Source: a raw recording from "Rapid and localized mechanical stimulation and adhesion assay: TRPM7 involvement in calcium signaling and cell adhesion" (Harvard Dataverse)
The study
The authors briefly vibrate the soft gel beside single human umbilical vein endothelial cells (HUVECs) with a glass probe and record intracellular calcium. One series varies the gel coating to vary adhesion; another compares TRPM7 siRNA with non-targeting siRNA.

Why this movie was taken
It is one of many recordings in the coating series, made to compare cells across coatings; it was not picked for what it shows. Here the 20 kPa polyacrylamide gel had 5% of the normal fibronectin and no crosslinker; no siRNA. Left: DIC. Right: same field, YPet/ECFP ratio of the Cameleon calcium sensor (higher = more calcium): blue 1.5 or less, cyan 2.0, green 2.7, yellow 3.7, red 5 or more. Brightness follows sensor fluorescence; colour in dim areas is unreliable. Widefield, 40x; about 0.4 µm per pixel (inferred). 18 unevenly spaced frames over 412 s: frames 1-5 (0-120 s) are baseline, 30 s apart; frames 6-13 (200-262 s) are 5-10 s apart; then every 30 s. The stimulus (about 207 Hz) fell in the unfilmed gap between frames 5 and 6; its exact time and the probe position are not logged. Fluorescence was smoothed and background-subtracted, without bleach or drift correction.

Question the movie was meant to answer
Does the calcium ratio in this cell change after the vibration, and if so, where, how much and for how long?

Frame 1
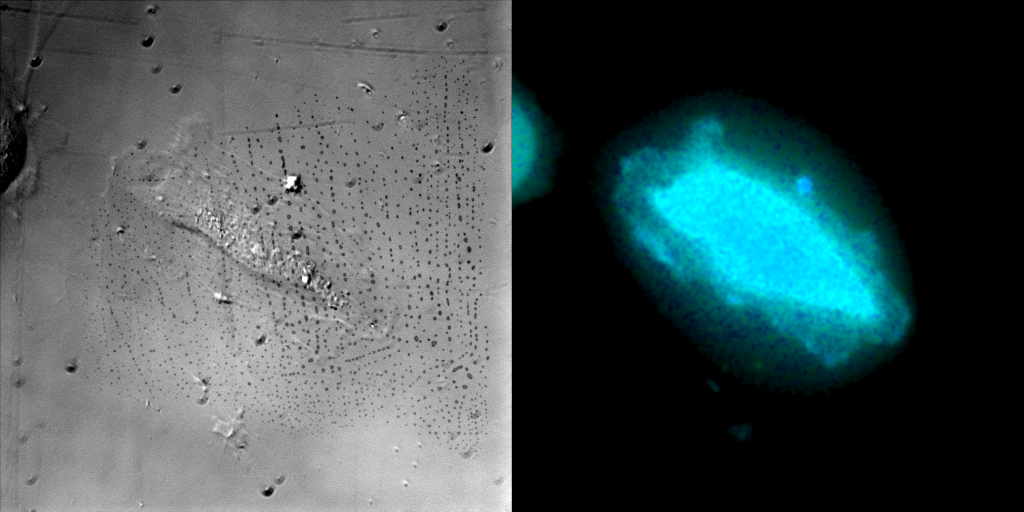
A single HUVEC is resting on a soft gel, holding its cytosolic calcium low and even before the vibration. Endothelial cells normally do this by pumping calcium out across the plasma membrane and into the ER, against a steep inward gradient. Mechanical force can open cation channels such as TRPM7, and ER release through IP3 receptors can amplify the entry. Cameleon reports the result: calcium-bound calmodulin folds onto its M13 peptide, which raises FRET and the YPet/ECFP ratio.

The experiment asks whether gel motion reaches this machinery through adhesion. Fibronectin here is sparse and not crosslinked to the gel, so integrins probably have fewer, weaker anchors to pull on. The cell has nevertheless attached and spread: DIC shows an elongated, granular, organelle-rich body flanked by thin, irregular lamellae.

The ratio is about 2 throughout the cell body, perhaps slightly lower in its middle, with no hot spot or wave front. That fits a resting cell, although the ratio is not calibrated to concentration. The lamellae hold too little sensor for their ratio to be trusted, and the faint halo beyond them is probably out-of-focus light. A neighbour at the field edge has a similar ratio, so this level is not peculiar to one cell. One frame cannot exclude spontaneous oscillations; the remaining baseline will test that.

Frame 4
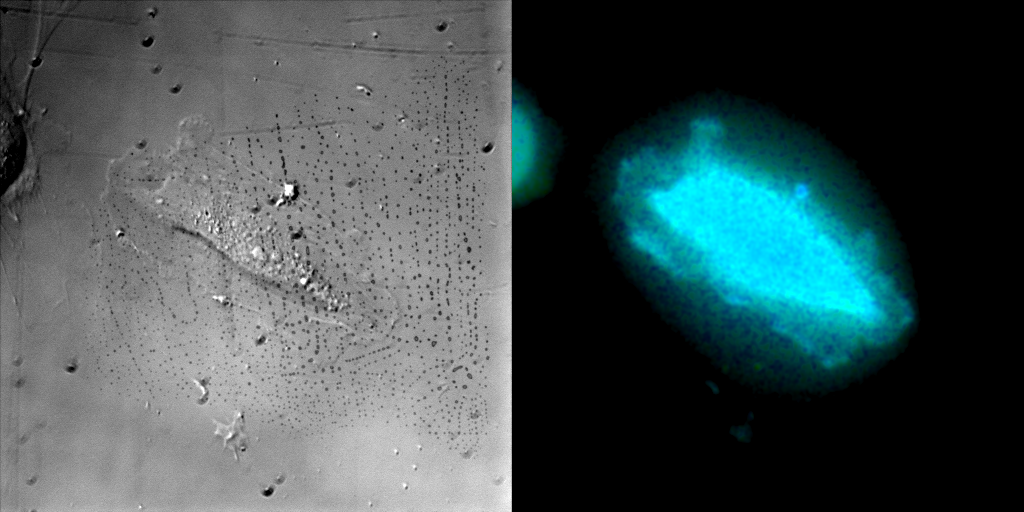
The cell is still holding its resting calcium level: at 90 s of real time (frame 4, labelled 73 s) the ratio is about 2 through the cell body, with no region rising progressively, so pumping and leak appear balanced before the stimulus. At 60 s (labelled 48 s) a higher ratio appears along one long flank and its lamella edges while the opposite side falls. The bright particle beside the cell also turns low on one edge, the neighbour splits the same way, and in the cell all of this is gone by the next frame. A much weaker split of the opposite sense is present at 30 s. A real calcium influx would not produce such paired rims in two separate cells, so this is most likely a small residual shift between the YPet and ECFP images.

The baseline therefore shows no spontaneous oscillation so far, although a transient shorter than the sampling gap could be missed. The cell keeps its elongated shape and its spread area, so it remains attached despite sparse fibronectin. Its lamella edges look crisper and more scalloped in DIC, but surrounding debris sharpens too, so focus rather than ruffling may explain this.

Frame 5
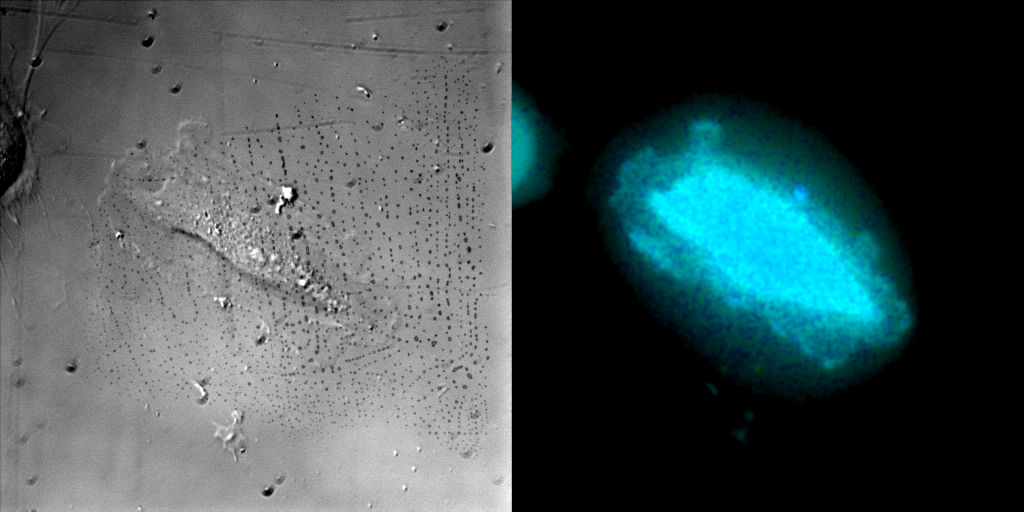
The HUVEC is still at rest: between 90 and 120 s of real time (labelled 73 and 97 s) the ratio stays near 2 throughout the cell body and out to both narrow ends, with no focus, wave or spreading rise, and the neighbour holds a similar level. Calcium leak and extrusion therefore still appear balanced, and the flank-to-flank difference seen at 60 s has not returned in the cell, which supports reading it as an image shift.

The middle of the cell body again reads about 1% lower than its margins. Buffered calcium should even out over this distance within tens of seconds, so a lasting difference this small more likely reflects cell thickness, the nuclear region or background subtraction than a maintained calcium gradient.

The lamellae keep their outline and the body neither rounds nor shortens, so the sparse fibronectin still supports attachment. The lamella edges and the neighbour's fibres become sharper in DIC together with the debris on the gel, while the whole view creeps by about 2 µm from its starting position; both point to focus and stage drift rather than ruffling. Small sensor-bearing fragments on the gel near the cell also read about 2, so they too are at a resting ratio, and the larger spiky one has pushed out a knob since 60 s.

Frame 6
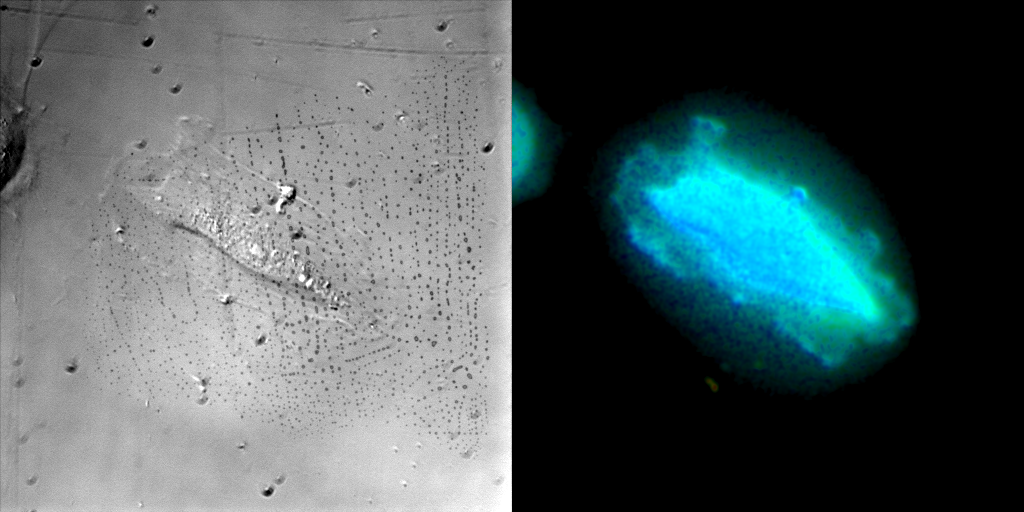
The HUVEC now shows a small, local rise in calcium ratio in the first frame after the vibration (frame 6, about 200 s of real time despite its 121 s label). At one narrow end, body and thin lamella together rise from about 1.97 to 2.05, while the opposite end and the middle of the body stay at baseline. The step is only 4%, but this end varied by less than 1% through the baseline. Local entry through force-sensitive channels is a plausible cause; a subtle focus or background difference cannot be fully excluded.

A small sensor-bearing fragment on the gel, some 30 µm from the cell margin, changes much more, from about 2.0 to 3.5. Ratios in dim objects are unreliable, yet equally dim light beside the cell does not change, so the fragment has probably gained calcium. A larger spiky fragment further out has gone, perhaps swept away by the probe or by fluid.

The flanks also split, one rising above 2 as the other falls, and the neighbour splits the same way. As at 60 s, this is better explained by a residual shift between the YPet and ECFP images than by calcium. The cell keeps its elongated footprint, so it has not visibly detached or contracted.

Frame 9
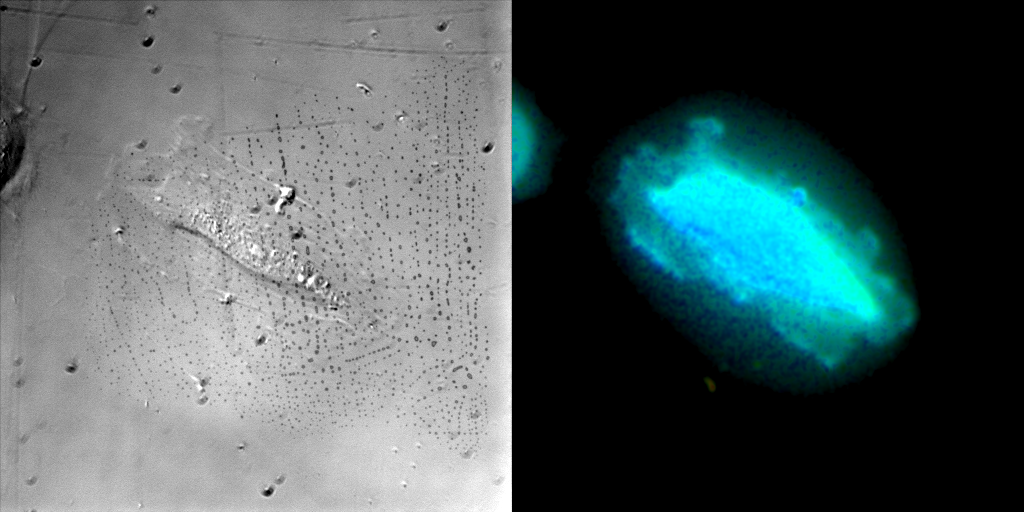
The HUVEC is showing a weak calcium response confined to one narrow end in the frames that follow the vibration. Between 205 and 224 s of real time (labels 145-194 s) that end reaches about 2.08, roughly 5% above its baseline, and the excess tapers away over about 35 µm toward the middle, which stays near 1.95. The thin lamella around this end rises by a similar amount, while the opposite end stays at baseline. A local rise that fades with distance fits modest entry near that end, with buffering and pumping preventing its spread.

In an earlier HUVEC study with a similar probe, most cells answered with a whole-cell rise that needed both calcium entry and IP3-driven ER release; blocking ER uptake or phospholipase C left mainly local responses near the probe [PMC3203865]. The ER amplification step was therefore probably not recruited here, perhaps because sparse fibronectin transmitted little force, although a larger response could have ended within the unfilmed gap.

The small fragment on the gel remains high, at about 3.4-3.6. The flank-to-flank split weakens at 214 s and returns at 224 s, in step with the neighbour, so it is still best read as image shift; the raised end does not follow it. The unchanged footprint argues against detachment or strong contraction.

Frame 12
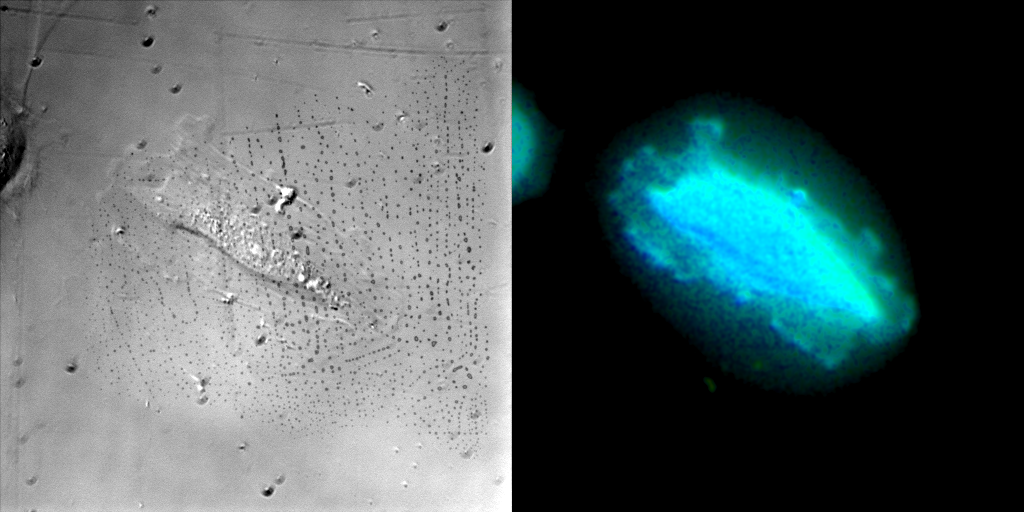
The HUVEC is still holding a slightly raised calcium ratio at one narrow end, roughly half a minute to a minute after filming resumed; these frames, at 233-252 s of real time, are only about 10 s apart despite their labels. Corrected for the flank pattern, that end is about 3-4% above its baseline, down from about 5%, while the rest of the body stays near 2. The excess neither builds nor spreads as IP3-driven ER release would, so entry at this end has probably ceased or is being matched by extrusion.

The small fragment on the gel is recovering faster, from about 3.6 at 233 s to 2.8 at 252 s. If its ratio reports calcium, the fragment is still sealed and able to pump or sequester it, because a ruptured one should stay high.

The cell's two flanks become nearly equal, then separate again into a slightly higher and a lower side, without the body as a whole rising. Repeated calcium entry might make one flank fluctuate, but it should not lower the opposite flank each time, nor split the neighbour in the same direction. This again supports image shift.

The neighbour stays near 2 overall, and the cell keeps its spread outline, with no visible contraction or detachment.

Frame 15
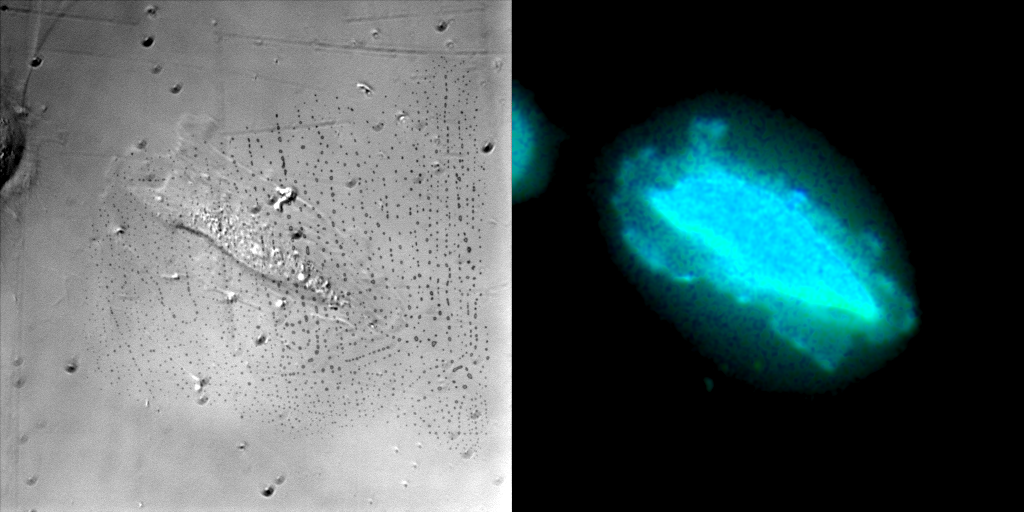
The HUVEC is slowly clearing its local calcium excess, now about one to two minutes of real time after filming resumed (262-322 s). The raised narrow end remains only about 3% above its baseline, and no cell-wide response has developed. The small fragment on the gel has fallen from about 2.6 to 2.1-2.2, almost back to rest, so the main cell's end recovers more slowly than the fragment; continued weak entry there is one possible reason.

The middle of the body stays near a ratio of 2 while the flanks even out, separate weakly, then reverse: the formerly lower flank is now slightly above the other. A wave of ER release could move calcium across the cell, but the spaced frames show no front crossing the middle. The lamella edges facing the newly higher flank rise with it and the neighbour reverses at the same moment, which fits a reversed shift between the YPet and ECFP images better than influx.

The narrow end stays raised through the reversal, so image shift does not explain it. Thin-cell geometry is also unlikely, because the opposite thin end never rose. The unchanged footprint shows that the cell remains attached.

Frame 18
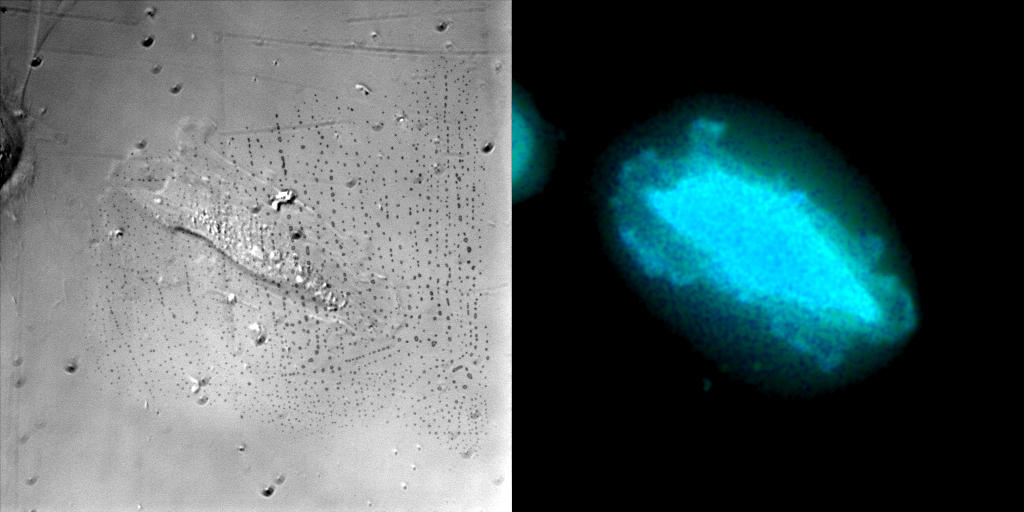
The HUVEC returns close to resting calcium by the end of the recording. Its raised narrow end is still about 3% above baseline at 352 s of real time (labelled 364 s), falls to under 2% at 382 s, and at 412 s is at about 1.98, within about 1% of where it began. Extrusion across the plasma membrane and uptake into the ER would produce such a decline. Because this end started at the body's level, rose after the vibration and then declined, it behaves as a transient rather than a standing difference. The small fragment on the gel stays near 2.1, close to its resting ratio.

The raised flank persists at 352 s, slightly stronger, then disappears by 382 s. The low rims on the opposite lamella edge and attached particle fade at the same time, which favours realignment of the YPet and ECFP images.

The movie therefore shows a weak local response and no cell-wide one from 200 to 412 s. A larger transient during the 80 s unfilmed gap remains possible. Sparse fibronectin may have limited the force reaching channels, but one cell cannot establish that, and without an agonist its capacity to respond fully is untested. Its nearly unchanged spread outline argues against gross detachment, though not against weak anchorage.

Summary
Endothelial cells hold cytosolic calcium low by balancing leak against pumping across the plasma membrane and into the ER. Gel motion could pull on integrin anchors and open force-sensitive channels such as TRPM7, and ER release could amplify the entry. Cameleon would report this as a higher YPet/ECFP ratio.

In real time, this HUVEC stayed near a ratio of 2 throughout the baseline (0-120 s), apart from a flank-to-flank split at 60 s (labelled 48 s) and a weaker, opposite one at 30 s. When filming resumed at 200 s (labelled 121 s), one narrow end had risen slightly. It peaked about 5% above baseline, then recovered gradually. The flank split came and went, reversed at 322-352 s (labels 339-364 s) and was gone by 382 s. The neighbour split in step with it, which favours residual misalignment of the YPet and ECFP images over calcium entry. The spread outline changed by no more than a few micrometres, so the cell neither detached nor strongly contracted.

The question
Yes, but weakly and locally. One narrow end rises from 1.97 in the baseline to about 2.05 at 200 s and 2.08 at 205-224 s. The excess fades over about 35 µm toward the middle. It is still about 3% at 352 s and about 1% at 412 s, so it lasts at least 150 s. The middle and the opposite end stay at baseline. This end varied by less than 1% before stimulation, and its rise survives the reversal of the flank split, so image shift does not explain it; a subtle focus or background effect is less easily excluded. A larger transient in the unfilmed 120-200 s would be missed. In HUVECs on fully coated gels, whole-cell responses needed entry plus IP3-driven ER release, and blocking ER uptake or phospholipase C left mainly local ones [PMC3203865]; the amplification step probably failed here. Two other cells recorded on the same sparse coating that day show much clearer rises, starting at one edge region, so sparse fibronectin does not by itself prevent a response.

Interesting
1. A sensor-bearing fragment about 7 µm long, some 30 µm from the cell margin, goes from a ratio of about 2.0 to 3.5 across the stimulus and returns to about 2.1 by 292 s. It may be a sealed piece of cell left on the gel that can admit and clear calcium. The change is clear and equally dim light nearby is steady, but the fragment is dim and its origin unknown. A larger spiky fragment beyond it vanished in the gap, perhaps swept off by the probe. Filming during stimulation, with a membrane dye and calcium-free medium, would test this.

2. The bright particle beside the flank moves inward, about 2-4 µm relative to the cell by 120 s and 3-5 µm by 200 s, then stays there. Lamellar actin flow may have carried it. The movement exceeds the roughly 2 µm drift of the view, but the particle also changes shape, so it could be rolling debris. Tracking coated beads with labelled actin, with and without a myosin or actin inhibitor, would test it.

3. The lamellae keep their extent to within a few micrometres despite sparse fibronectin. The cell may have deposited its own matrix or settled on adsorbed serum proteins; this is a guess. Fibronectin staining, fibronectin knockdown and serum-free plating would test it.

4. The neighbour has fine peripheral fibres, clearest at 120 s. They could be retraction fibres or filopodia. The fibres are clear, but their identity is not, and focus governs their visibility. Focus-locked imaging of actin and membrane would distinguish them.

